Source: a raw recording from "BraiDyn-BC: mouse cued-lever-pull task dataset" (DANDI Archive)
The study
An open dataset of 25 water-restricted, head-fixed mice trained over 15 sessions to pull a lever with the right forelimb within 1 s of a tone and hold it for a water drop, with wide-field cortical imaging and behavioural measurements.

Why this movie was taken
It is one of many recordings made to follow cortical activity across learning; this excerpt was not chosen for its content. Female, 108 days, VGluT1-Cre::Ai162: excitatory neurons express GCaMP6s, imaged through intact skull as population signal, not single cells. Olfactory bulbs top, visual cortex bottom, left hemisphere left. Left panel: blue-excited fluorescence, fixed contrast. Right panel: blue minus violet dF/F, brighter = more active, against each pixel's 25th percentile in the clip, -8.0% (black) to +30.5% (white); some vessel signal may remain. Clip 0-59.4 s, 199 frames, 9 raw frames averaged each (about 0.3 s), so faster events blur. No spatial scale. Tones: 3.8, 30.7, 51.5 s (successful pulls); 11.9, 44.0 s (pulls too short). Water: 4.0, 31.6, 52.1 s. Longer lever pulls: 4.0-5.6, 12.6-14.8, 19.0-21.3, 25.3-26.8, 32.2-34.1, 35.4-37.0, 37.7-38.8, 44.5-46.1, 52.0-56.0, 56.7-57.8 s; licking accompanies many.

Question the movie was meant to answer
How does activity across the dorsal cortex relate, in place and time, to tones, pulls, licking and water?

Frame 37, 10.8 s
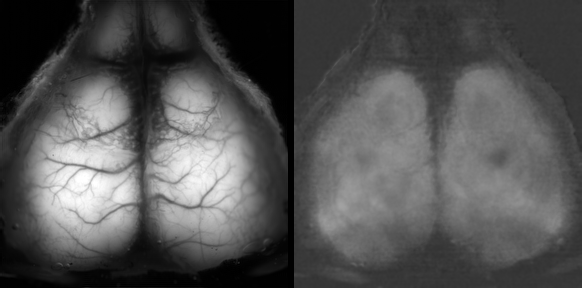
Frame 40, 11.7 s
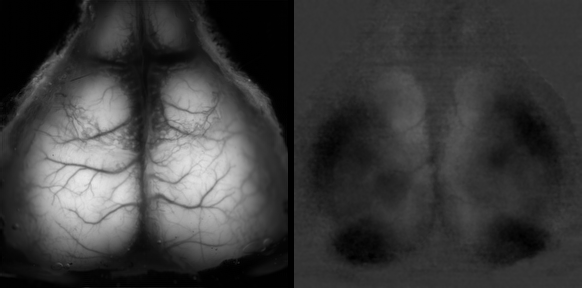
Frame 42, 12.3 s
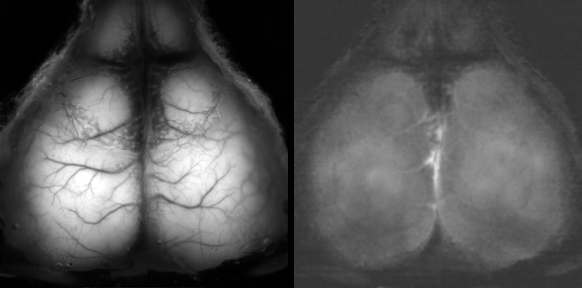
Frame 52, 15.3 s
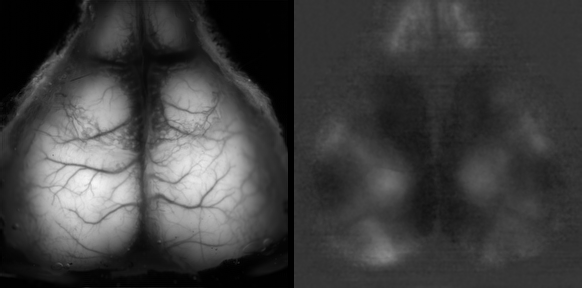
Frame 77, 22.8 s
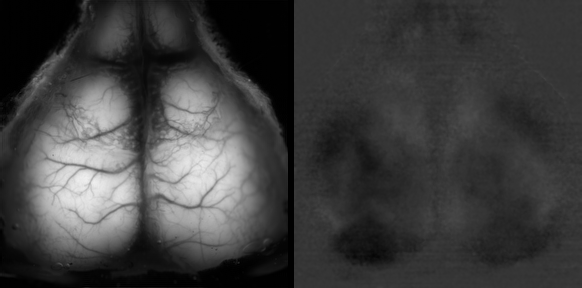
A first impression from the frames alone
Surges and action bouts recur at a nearly regular spacing of about 6-8 s. Surges near 10.8, 17.1, 23.4, 30.0, 37.2, 43.5 and 50.7 s are separated by about 6.3-7.2 s, and the first action of each bout (4.0, 12.1, 19.0, 25.3, 31.6, 37.7, 44.5, 52.0 s) by about 6-8 s, although only five bouts had tones. The notes describe recurring states but no rhythm. The mouse may be self-timing attempts, the task's waiting rule may impose the interval, or a slow arousal or vasomotor rhythm may gate both cortex and action. One minute holds too few cycles to prove rhythmicity, and the 37.2 s surge comes with licking.

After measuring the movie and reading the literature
Six-to-eight-second spacing: partly task-paced, rhythm unproven
In one minute from one mouse, whole-cortex brightenings and bouts of lever pulling can be picked out every 6-8 seconds, but many other events lie between them; five of the seven bout intervals contain a wait like the one the task imposes, two do not, and a genuine rhythm is neither shown nor fully excluded.

What is not settled comes first. The full session, violet channel, pupil and video were not available, so no cause of the spacing could be tested directly. The claim rests on seven intervals in one minute from one mouse.

The events themselves are real. All seven quoted surges match cortex-wide peaks 6-11% above baseline, and drift and repeated frames do not explain them. Nine-frame averaging and the per-pixel baseline could not create a 6 s cycle; a short excerpt with chosen events could. The clip has 22 peaks and 20 pulls. Strong peaks chain at 6.0-7.5 s no longer than when their order is shuffled (P=0.63; 0.07 with weak peaks). The global signal shows a small 6.3 s autocorrelation within red noise (P=0.06-0.16), while simulated surges are caught 98.5% of the time.

Some measurements point the other way. Pull onsets chain longer than shuffled pulls (P=0.03-0.07). Frontal cortex has a 6.3 s bump in corrected and raw blue signal (P about 0.003), and it survives a weakly fitting lever-and-lick regression. On day 11 the same mouse's peaks form an unusually long chain (P<0.001). But the bump fails correction over 30 tests, fades from 0.50 to 0.11 between halves, and is absent posteriorly, in day-11 autocorrelation and at rest. One of five other movies shows a 6-8 s global peak, and there behaviour removes it.

The task supplies part of the pacing. A cue is due after 3-4 s and is postponed another 3-4 s by an early pull. All five tones came 3.4-3.9 s after the last pull ended. Five of seven bout intervals contain a 3.8-4.8 s wait, and four of those contain a tone. Two do not contain a wait over 2.1 s, yet last 6.3 and 6.1 s. The rule is therefore a partial explanation, not a complete one. Cortical signal falls after release and recovers before the next pull, consistently in appearance but individually significant in only one of four task movies.

Across four task movies, twelve uncued long waits lie at 3.1-4.4 s and none at 2.5-3.0 s. Seven come from one mouse, so learned waiting is an inference.

Nearest known work is an uncued widefield lever-pull study in which four of six mice learned a 3 s lockout, and the authors attribute neural oscillations largely to repetitive pulls. Parts of the source paper that were read give the rule but no rhythm analysis. My reading is partial task pacing plus selection, about 60%; an autonomous rhythm remains possible, about 10%.

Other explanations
1. Pure selection from irregular peaks about 3 s apart. For: 22 peaks, P=0.63 for strong peaks. Against: pull-chain P=0.03-0.07, frontal P=0.002-0.007. Overlaps with the best account; on its own about 20%.
2. Self-timing reset by the last action. For: 12 uncued waits at 3.1-4.4 s. Against: 31 shorter uncued gaps; 2 of 7 intervals lack a wait; an unlisted cue cannot be excluded; no fixed surge latency after release (1.8-4.4 s). About 35% as a contributor, not exclusive.
3. Autonomous 6-7 s cortical or arousal rhythm gating action. For: the two uncued, wait-free intervals; frontal bump in raw and corrected signal; residual bump; day-11 chain. Against: fails correction, weak in the second half, not in day-11 autocorrelation or at rest, absent posteriorly. About 10%.
4. Haemodynamics or vasomotion. For: midline vessel brightens near pulls, its own 6.3 s bump is 0.21, P=0.06. Against: midline minus frontal has no such peak (P=0.35), and the surges fill tissue. The raw blue bump shows that violet subtraction did not create it, but blue also carries blood signal, so this is untested directly. About 5%.
5. Repeated frames or drift: excluded.

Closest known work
PMC9671502 (opened at keyword passages) is nearest. Same: head-fixed mice, widefield calcium, water-rewarded pulls; four of six mice learned a 3 s lockout with inter-pull intervals peaking at 3 s; authors say neural oscillations are likely enforced by repetitive recent pulls; pre-pull power mostly 0.1-0.7 Hz, which includes 6-8 s cycles. Different: no cue, no 6-8 s bout claim. Left as new: only an unproven 6.3 s frontal bump in one clip.
PMC12307678 (opened in part): the task rule.
Not opened, search openings only: PMC12005370 (waiting in rats), PMC8860451 (self-timed licking), PMC12361817 (awake vasomotion 0.05-0.25 Hz), PMC13738511 (rotational cortex-wide dynamics and cued behaviour).

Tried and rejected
AR(1)/AR(2) spectral and autocorrelation tests with positive control. Peak chains and Rayleigh with shuffled intervals. Spatial-uniformity criterion for surges: irregular 1.5-10.2 s intervals. Merging rules. Release- and pull-locked averages; a fixed post-release surge latency rejected (1.8-4.4 s). Regional traces. Lever/lick regression and waiting-rule simulation. Pull-chain null, per-interval wait count, raw-blue and midline tests, half-clip split. My stronger first claim, that the task rule accounts for most of the spacing, was narrowed by a check. Averaging 9 frames (0.3 s) and the 25th-percentile baseline cannot create a 6 s cycle (inference); the one-minute excerpt and choice of events can make one appear.

